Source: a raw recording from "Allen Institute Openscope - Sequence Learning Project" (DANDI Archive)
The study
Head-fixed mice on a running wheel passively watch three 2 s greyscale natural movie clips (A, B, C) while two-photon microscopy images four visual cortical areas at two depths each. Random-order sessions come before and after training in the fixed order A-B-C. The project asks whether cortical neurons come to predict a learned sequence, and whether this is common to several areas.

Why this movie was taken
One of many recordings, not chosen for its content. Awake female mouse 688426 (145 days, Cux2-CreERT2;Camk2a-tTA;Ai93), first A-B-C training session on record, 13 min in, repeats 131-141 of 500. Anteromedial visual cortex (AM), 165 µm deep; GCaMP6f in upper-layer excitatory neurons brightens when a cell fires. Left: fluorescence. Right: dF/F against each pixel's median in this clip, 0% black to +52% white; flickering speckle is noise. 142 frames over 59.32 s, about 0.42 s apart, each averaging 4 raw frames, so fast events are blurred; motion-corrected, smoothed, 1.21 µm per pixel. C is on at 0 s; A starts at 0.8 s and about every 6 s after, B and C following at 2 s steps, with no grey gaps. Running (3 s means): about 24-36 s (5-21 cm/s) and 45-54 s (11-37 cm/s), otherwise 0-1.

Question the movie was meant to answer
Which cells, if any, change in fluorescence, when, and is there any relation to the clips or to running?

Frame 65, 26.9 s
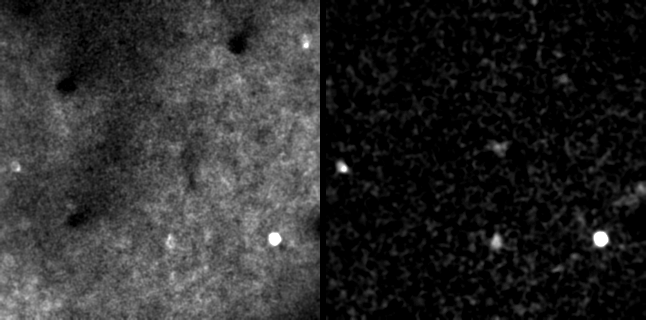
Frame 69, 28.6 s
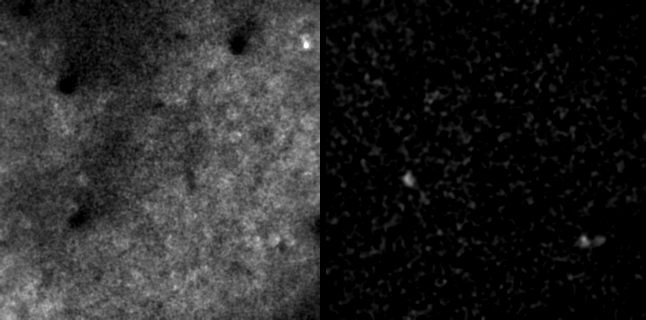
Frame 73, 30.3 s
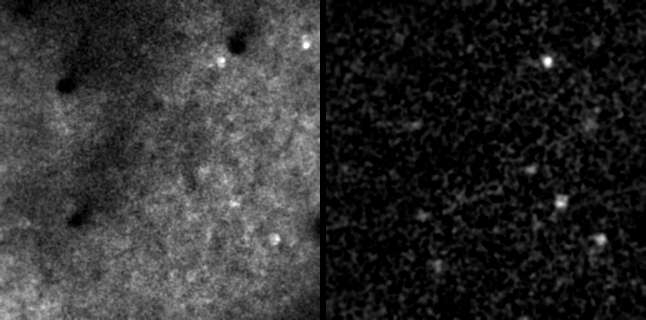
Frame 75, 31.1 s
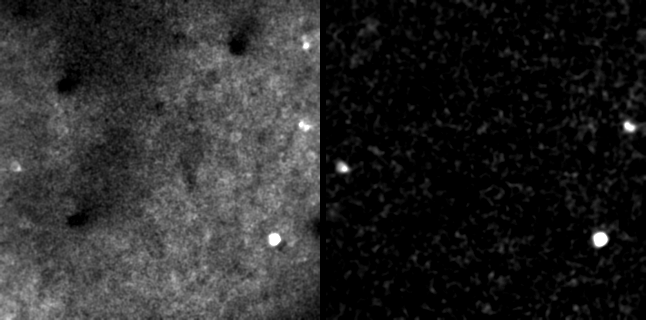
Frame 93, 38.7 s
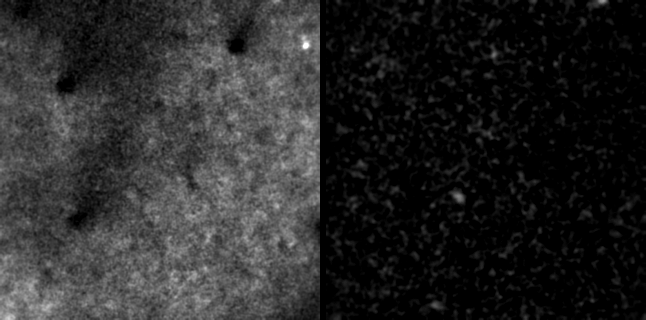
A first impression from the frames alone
The running-linked neuron's bursts cluster around clip switches, so it may signal transitions under a running or arousal gate. My notes call this cell active at every clip phase, but that refers to phases of the 6 s cycle. Folded on the 2 s clip period, the noted burst times (26.5, 29.0, 30.7, 32.4, 36.6, 44.6, 47.1, 48.8, 50.9 s) all fall within about 0.4 s of a switch between clips. The cell is near silent or fading mid-clip or late in a clip (28.6, 32.0, 46.7, 50.1 s). Seen: it is past the ceiling at 26.9, 31.1, 44.6, 45.4, 47.1 and 48.8 s, and weak or absent at 28.6, 32.0 and 50.5 s. Exceptions: it stays bright to 33.7 s, does not burst clearly at the 34.8 s switch, and misses the 52.8 s switch. Inference: one mixed signal (arousal times scene change) would explain both the pauses during running and the lack of clip preference. Several bursts start before the switch (26.5, 32.4, 44.6 s), so a pure onset response fails. Anticipation of switch timing or an intrinsic rhythm near 2 s would fit. The window was chosen after seeing the data, and 0.42 s averaging blurs onsets.

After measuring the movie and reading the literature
Running-linked neuron bursts near video clip changes
One mouse visual-cortex neuron, active mainly around running, fired in bursts timed to the change from one 2 s video clip to the next, with 19 of 24 bursts over two days beginning shortly before the change, though why it does so is untested.

Whether this neuron anticipates, recovers from suppression, or follows image content could not be tested: that needs the full unaveraged recording, random-order running data for the same cell, finer behaviour and the clips. What follows is about timing in one cell.

A layer 2/3 neuron in area AM is nearly silent while the mouse stands and bursts around two running bouts. The first reader noticed that the bursts sit near clip switches. That is correct in the pixels: a simple rule recovers the same nine times, 9 of 9 between -0.49 and +0.21 s of a switch. Laxer rules add exceptions, notably a mid-clip event at 43.8 s. Alone, this is weak: two free-running bouts would agree this well 19-36% of the time, and peak times are no better than interval shuffles.

The useful test is the next day's movie. Aligning vessels predicts the cell to within about 2 pixels, and a running-linked cell is there. It was not part of the reader's selection, yet its events repeat at 2.00 s at the predicted phase: p 0.003-0.007 with each bout's rhythm kept, weaker (0.006-0.13) when only never-saturated pixels are used. Over both days a rise accompanies 18 of 27 switches in running blocks and 3 of 31 in still ones, within a one-second window chosen afterwards. A relation to the clip clock is likely; a free-running rhythm is not.

Do bursts start before the switch? By half-rise, 19 of 24 do. A neighbouring clip-general cell rises just after switches. The target leads it in the main movie by every rule tried, but on day 2 only by some (p 0.001 to 0.62). Averaging of four frames and display clipping can shift a start by up to about a frame; they cannot create the locking. A plain onset response is therefore unlikely, not excluded.

Rises precede entry into all three clips but unevenly, with only 4 of 24 at C, and those are later. So image content late in each clip remains a serious rival, and "signals transitions" is too strong. Running is an association: bursts occur at its edges and one day-2 burst at measured zero speed. Image shifts show no 2 s rhythm, but speed was too coarse to exclude movement paced by clips.

The nearest published kind is the visual-cortex cell suppressed by a stimulus, recovering to peak at the next onset, indifferent to image identity and strongly tied to running. Such ramps have been attributed to elapsed time rather than prediction, and in one task were rare in excitatory cells. What is left as new is one excitatory-line AM cell with a similar profile in gapless movies. No paper from this dataset was found.

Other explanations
1. Chance (about 12-15%). For: post hoc window; main movie alone inconclusive. Against: held-out repeat, p 0.003-0.007 on the core, though up to 0.13 with unsaturated pixels.

2. Intrinsic about-2 s rhythm (about 5-10%). For: main-movie intervals mostly 1.7-2.5 s. Against: six bouts over two days share a phase (joint p 0.003). Not tested without clips.

3. Pure onset response (about 10%). For: peaks fall just after the switch; day-2 lead over the reference cell is not significant by some rules (p up to 0.62); averaging blurs starts. Against: 19 of 24 half-rises precede the switch; lead significant in the main movie by all rules.

4. Late-clip image content (about 20%). For: many cells here are clip-phase locked; only 4 of 24 rises belong to entry into C, and timing differs by clip. Against: needs similar late timing in three clips.

5. Running, whisking or pupil paced by the switches (about 12%). For: the cell follows running. Against: image-shift steps show no 2 s lock (p 0.92, 0.37). Untested with fine speed.

6. Focus, motion or light artefact (about 1-2%). Against: soma-only; neighbours do not share it; decay about 0.45 per frame. For: whole-image correlation was 2 s locked in the main movie, probably from cell activity.

7. Averaging/display. 4-frame averaging, smoothing and linear half-rise can shift a start by up to about a frame, and clipping biases it early. They cannot create locking to the clip clock, but could shrink or inflate the lead.

8. Wrong cell on day 2 (about 5-10%). Against: about 2 px from prediction and running-linked (mean 176 running, -19 still).

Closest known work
Nearest: PMC12094227 (opened). Same: STIM-OFF cells (clusters 4, 5), in all visual areas and including pyramidal cells, are suppressed during the stimulus, not image-specific and more strongly modulated by running and pupil; cluster 5 peaks at stimulus onset then rapidly inactivates. Differs: flashed images with grey gaps, change-detection task, spikes. Left as new: one Cux2-line AM cell showing a similar profile at the switches of gapless 2 s movies, active mainly around running, on two days.

PMC7043888 (opened). Same: activity ramps before familiar images, peaks at onset, decays. Differs: VIP cells; rare in excitatory cells.

PMC13496207 (opened). Same: passive mice, L2/3 of medial visual cortex and PPC, pre-stimulus ramps; attributed to elapsed time, not prediction, and present in naive mice. Differs: no overt locomotion, grey gaps, audiovisual stimuli.

PMC10849505 (opened). Same: L2/3 sequence learning; more cells active at onset or just before the next element after training; ramp before the next sequence already present at baseline. Differs: V1, gratings, no running gate in the passages read.

PMC8967903 (opened) and PMC5030095 (opened). Same: excitatory neurons modulated by running, more with stimuli (V1: 47% against 28% in the dark). Differ: no timing to a scene switch.

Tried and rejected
Naive Rayleigh p (0.005): events are refractory and grouped in bouts. Main movie alone: inconclusive. Block-rotation test over all cells: clip-specific cells are 2 s locked too, so it is not evidence of switch coding. Raw day-2 Rayleigh on rise frames (p 0.04-0.18): threshold-dependent, replaced by the fixed-phase test. Peak times in the main movie: interval-shuffle p 0.30, against. Whole-image correlation 2 s locked: confounded by cell brightness. Screen for similar cells: missed the target itself on day 2, so its negative means little. First lead estimate (p 0.007 and 0.004) was too favourable: other timing rules and unsaturated pixels give day-2 p up to 0.62. The unsaturated-pixel traces are noisier and add doubtful events (21 rises against 14), so they are a bound, not a replacement.

